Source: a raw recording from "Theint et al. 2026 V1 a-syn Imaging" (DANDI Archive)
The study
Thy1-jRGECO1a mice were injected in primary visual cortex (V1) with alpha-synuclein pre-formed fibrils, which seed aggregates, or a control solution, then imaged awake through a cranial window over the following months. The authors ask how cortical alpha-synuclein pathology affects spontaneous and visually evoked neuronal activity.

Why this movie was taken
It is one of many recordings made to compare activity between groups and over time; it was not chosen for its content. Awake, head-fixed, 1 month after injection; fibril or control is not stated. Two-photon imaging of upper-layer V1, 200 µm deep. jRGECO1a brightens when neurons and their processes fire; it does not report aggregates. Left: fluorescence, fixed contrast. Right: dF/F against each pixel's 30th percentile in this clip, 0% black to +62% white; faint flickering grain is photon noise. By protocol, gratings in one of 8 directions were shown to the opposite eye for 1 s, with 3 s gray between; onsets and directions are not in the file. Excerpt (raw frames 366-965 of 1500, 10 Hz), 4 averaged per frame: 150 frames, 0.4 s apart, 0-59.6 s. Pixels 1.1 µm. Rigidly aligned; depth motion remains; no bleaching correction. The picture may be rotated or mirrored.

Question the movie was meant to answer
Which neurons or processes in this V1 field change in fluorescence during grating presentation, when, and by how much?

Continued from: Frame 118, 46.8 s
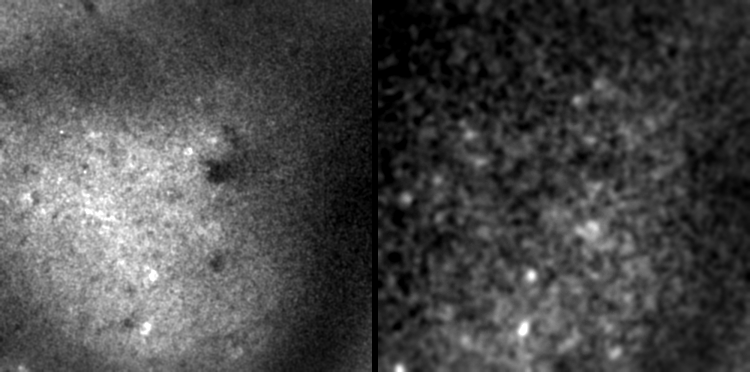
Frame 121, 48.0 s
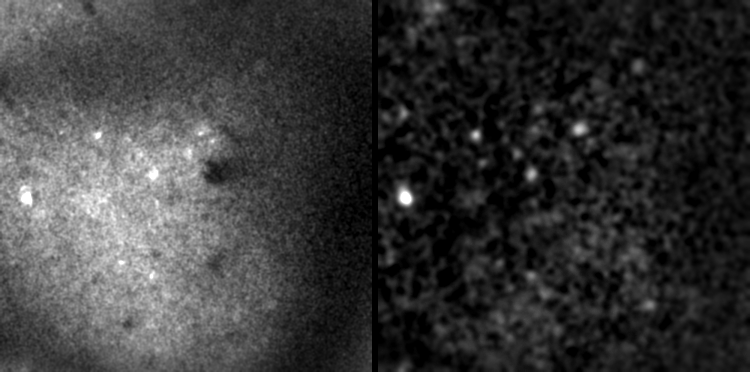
Firing passes to other neurons as the diffuse signal recedes, and two somata show gradual courses that fit continued but changing firing. Two neighbouring somata between the central vessel and the bright region flare together at 47.2 s, against falling neuropil, so spiking is likely. One is nearly gone by 47.6 s. The other, the recurring neuron, dims stepwise through 48.0 s, as expected if its firing slowed. Its flare follows the one at 43.2 s by 4.0 s, the fifth successive step on the grating cycle.

A cell at the field's edge, weak at 46.8-47.2 s, strengthens at 47.6 s and becomes the brightest at 48.0 s. Sustained spiking explains this build-up well, since the neuropil around it stays low. Smaller sites beside the vessel and in the bright region join it at 48.0 s.

Focus may still matter: one soma from 46.8 s vanishes in a frame or so, while the other weakens, is lost at 47.6 s and faintly reappears at 48.0 s. The recurring cell's timing supports a stimulus link; for the edge cell, which keeps building after that response has begun to fade, a grating origin is unknown.

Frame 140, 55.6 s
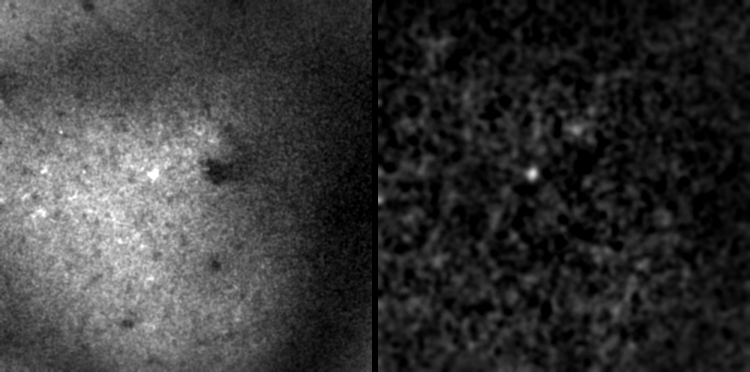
One neuron fires on while activity around it shifts, and then the better-lit side stays low for several seconds, broken by a strong flare. The edge cell keeps near its peak at 48.4-48.8 s and declines steadily to a weak signal at 50.0 s. It has been elevated for over 3 s, far longer than its calcium takes to clear, so it must have kept spiking beyond the length of one grating. Two somata on the dimmer side are strong at 49.2 s.

From 50.4 to 53.6 s the better-lit side lies mostly below baseline while the dim side is less affected or raised, so tilt or a slow change in one region fits better than one sharp dip. At 52.4 s the ring-shaped soma beside the central vessel flares strongly for one frame against this low background, so it probably spikes.

Neuropil peaks at 54.8 s across the field, twice the 4 s cycle after 46.8 s. At 55.6 s the recurring soma between the vessel and the bright region brightens, at the phase of its earlier responses. It gave no flare one cycle before, near 51.2-52.0 s, so it does not answer every cycle, as a direction preference, a changing brain state or lost focus could explain.

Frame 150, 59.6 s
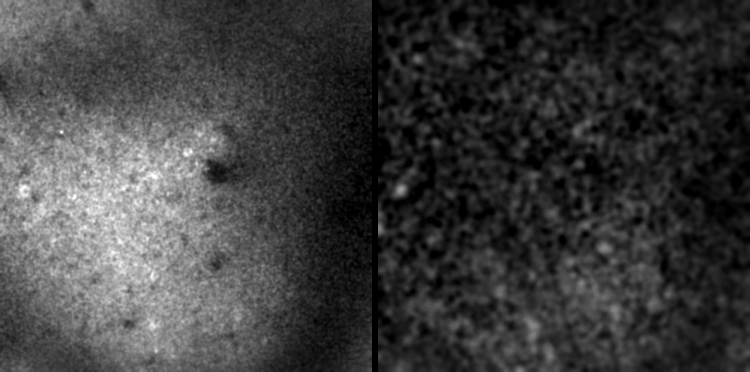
The recurring neuron peaks, several small sets follow, and the clip ends in diffuse signal. Its soma, already leading at 55.6 s, strengthens at 56.0 s against falling neuropil and is a trace by 56.4 s, so it fires for roughly a second. A ring-shaped neighbour is elevated then. At 56.8 s the better-lit side is below baseline while the dim side is not, which favours a tilted shift.

At 57.2 s two neurons deep in the bright region are strong. One fades to a weak signal at 57.6 s, strengthens again at 58.4 s and holds at 58.8 s with neighbours, a course that fits renewed spiking. At 58.4 s a ring about 13 µm from the 56.4 s site, probably a neighbouring cell, and two cells beside the vessel also flare; the ring dims slightly by 58.8 s while the vessel pair vanishes, as short bursts would.

By 59.6 s an edge soma leads, and neuropil is raised, mainly on one side. Across the clip most cells join at irregular times, but neuropil and the recurring neuron rise about every 4.0 s. That matches the grating cycle, so visual drive is likely for them, although unrecorded onsets leave their direction tuning unknown and movement on the same schedule is possible.

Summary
Excitatory neurons in upper-layer V1 admit calcium when they spike, and jRGECO1a reports each burst as brightening in the soma and surrounding processes. Here the network recruited sparse, changing sets of neurons, usually none to three strong somata at a time. Examples are two cells sustained at 1.6-2.4 s, the scattered group at 2.4 s, an adjacent pair with an edge cell at 16.8 s, and an edge cell that stayed elevated from 46.8 to 50.0 s. One soma between the central vessel and the bright region led repeatedly, at the same site within about 2 µm (11.2, 19.6, 23.2-24.0, 31.2-31.6, 35.2-36.0, 39.2-39.6, 43.2-44.0, 47.2-48.0, 55.6-56.0 s). In Thy1-jRGECO1a cortex the signal halves in 110-180 ms (PMC6181368), so somata that vanish within one 0.4 s frame fit spiking that has stopped; sustained ones must keep firing.

Field-wide drops (13.2, 26.0, 30.0, 32.8, 36.4, 44.8 s) interrupted these bouts. These low frames share a fine structure of their own, as expected if the brain returned to a similar shifted depth, so some off-times are hidden.

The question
The movie answers this partly. Neuropil fluorescence rises and falls with a period of 4.0 s, the grating cycle, by about 9 percentage points on the better-lit side. The recurring soma follows the same period: in 9 of 15 cycles, five of them in a row, it brightened in the same roughly 1.2 s window, usually to 45-60% dF/F. Its rhythm remains after field brightness is removed. Timing shuffled within cycles almost never gave rhythms this strong, and other recordings of the dataset, from this and other mice, contain cells with the same 4 s rhythm. Stimulus-linked responses are therefore likely for the neuropil and this cell. Only a few other sites show the rhythm, and overall somatic activity does not. Brightest somata exceed the 62% display limit. Without onsets, directions or group identity, neither tuning, true latency nor an alpha-synuclein effect can be judged.

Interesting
1. One soma answered most cycles, whatever direction was shown. It could be a broadly tuned neuron, or one driven by grating onset or arousal. Confidence is high that one site recurs every 4 s, moderate that vision drives it. Aligning its transients to stimulus logs would test this.

2. Neuropil follows the 4 s cycle while most somata do not. In mouse V1, neuropil responses to gratings are more reliable than those of neighbouring somata (PMC5519560), so distributed input may be seen here. Confidence is moderate, because depth shifts also change neuropil. Imaging a calcium-independent second fluorophore would separate them.

3. The dips are themselves timed: most fall within the 2 s after the recurring cell's active window, and almost none during the neuropil rise. The mouse may move in response to the gratings, or the neuropil may fall after its response. Confidence is fairly high for depth movement in the sharp dips, low for its cause. Running, pupil and vessel-diameter recordings would test this.

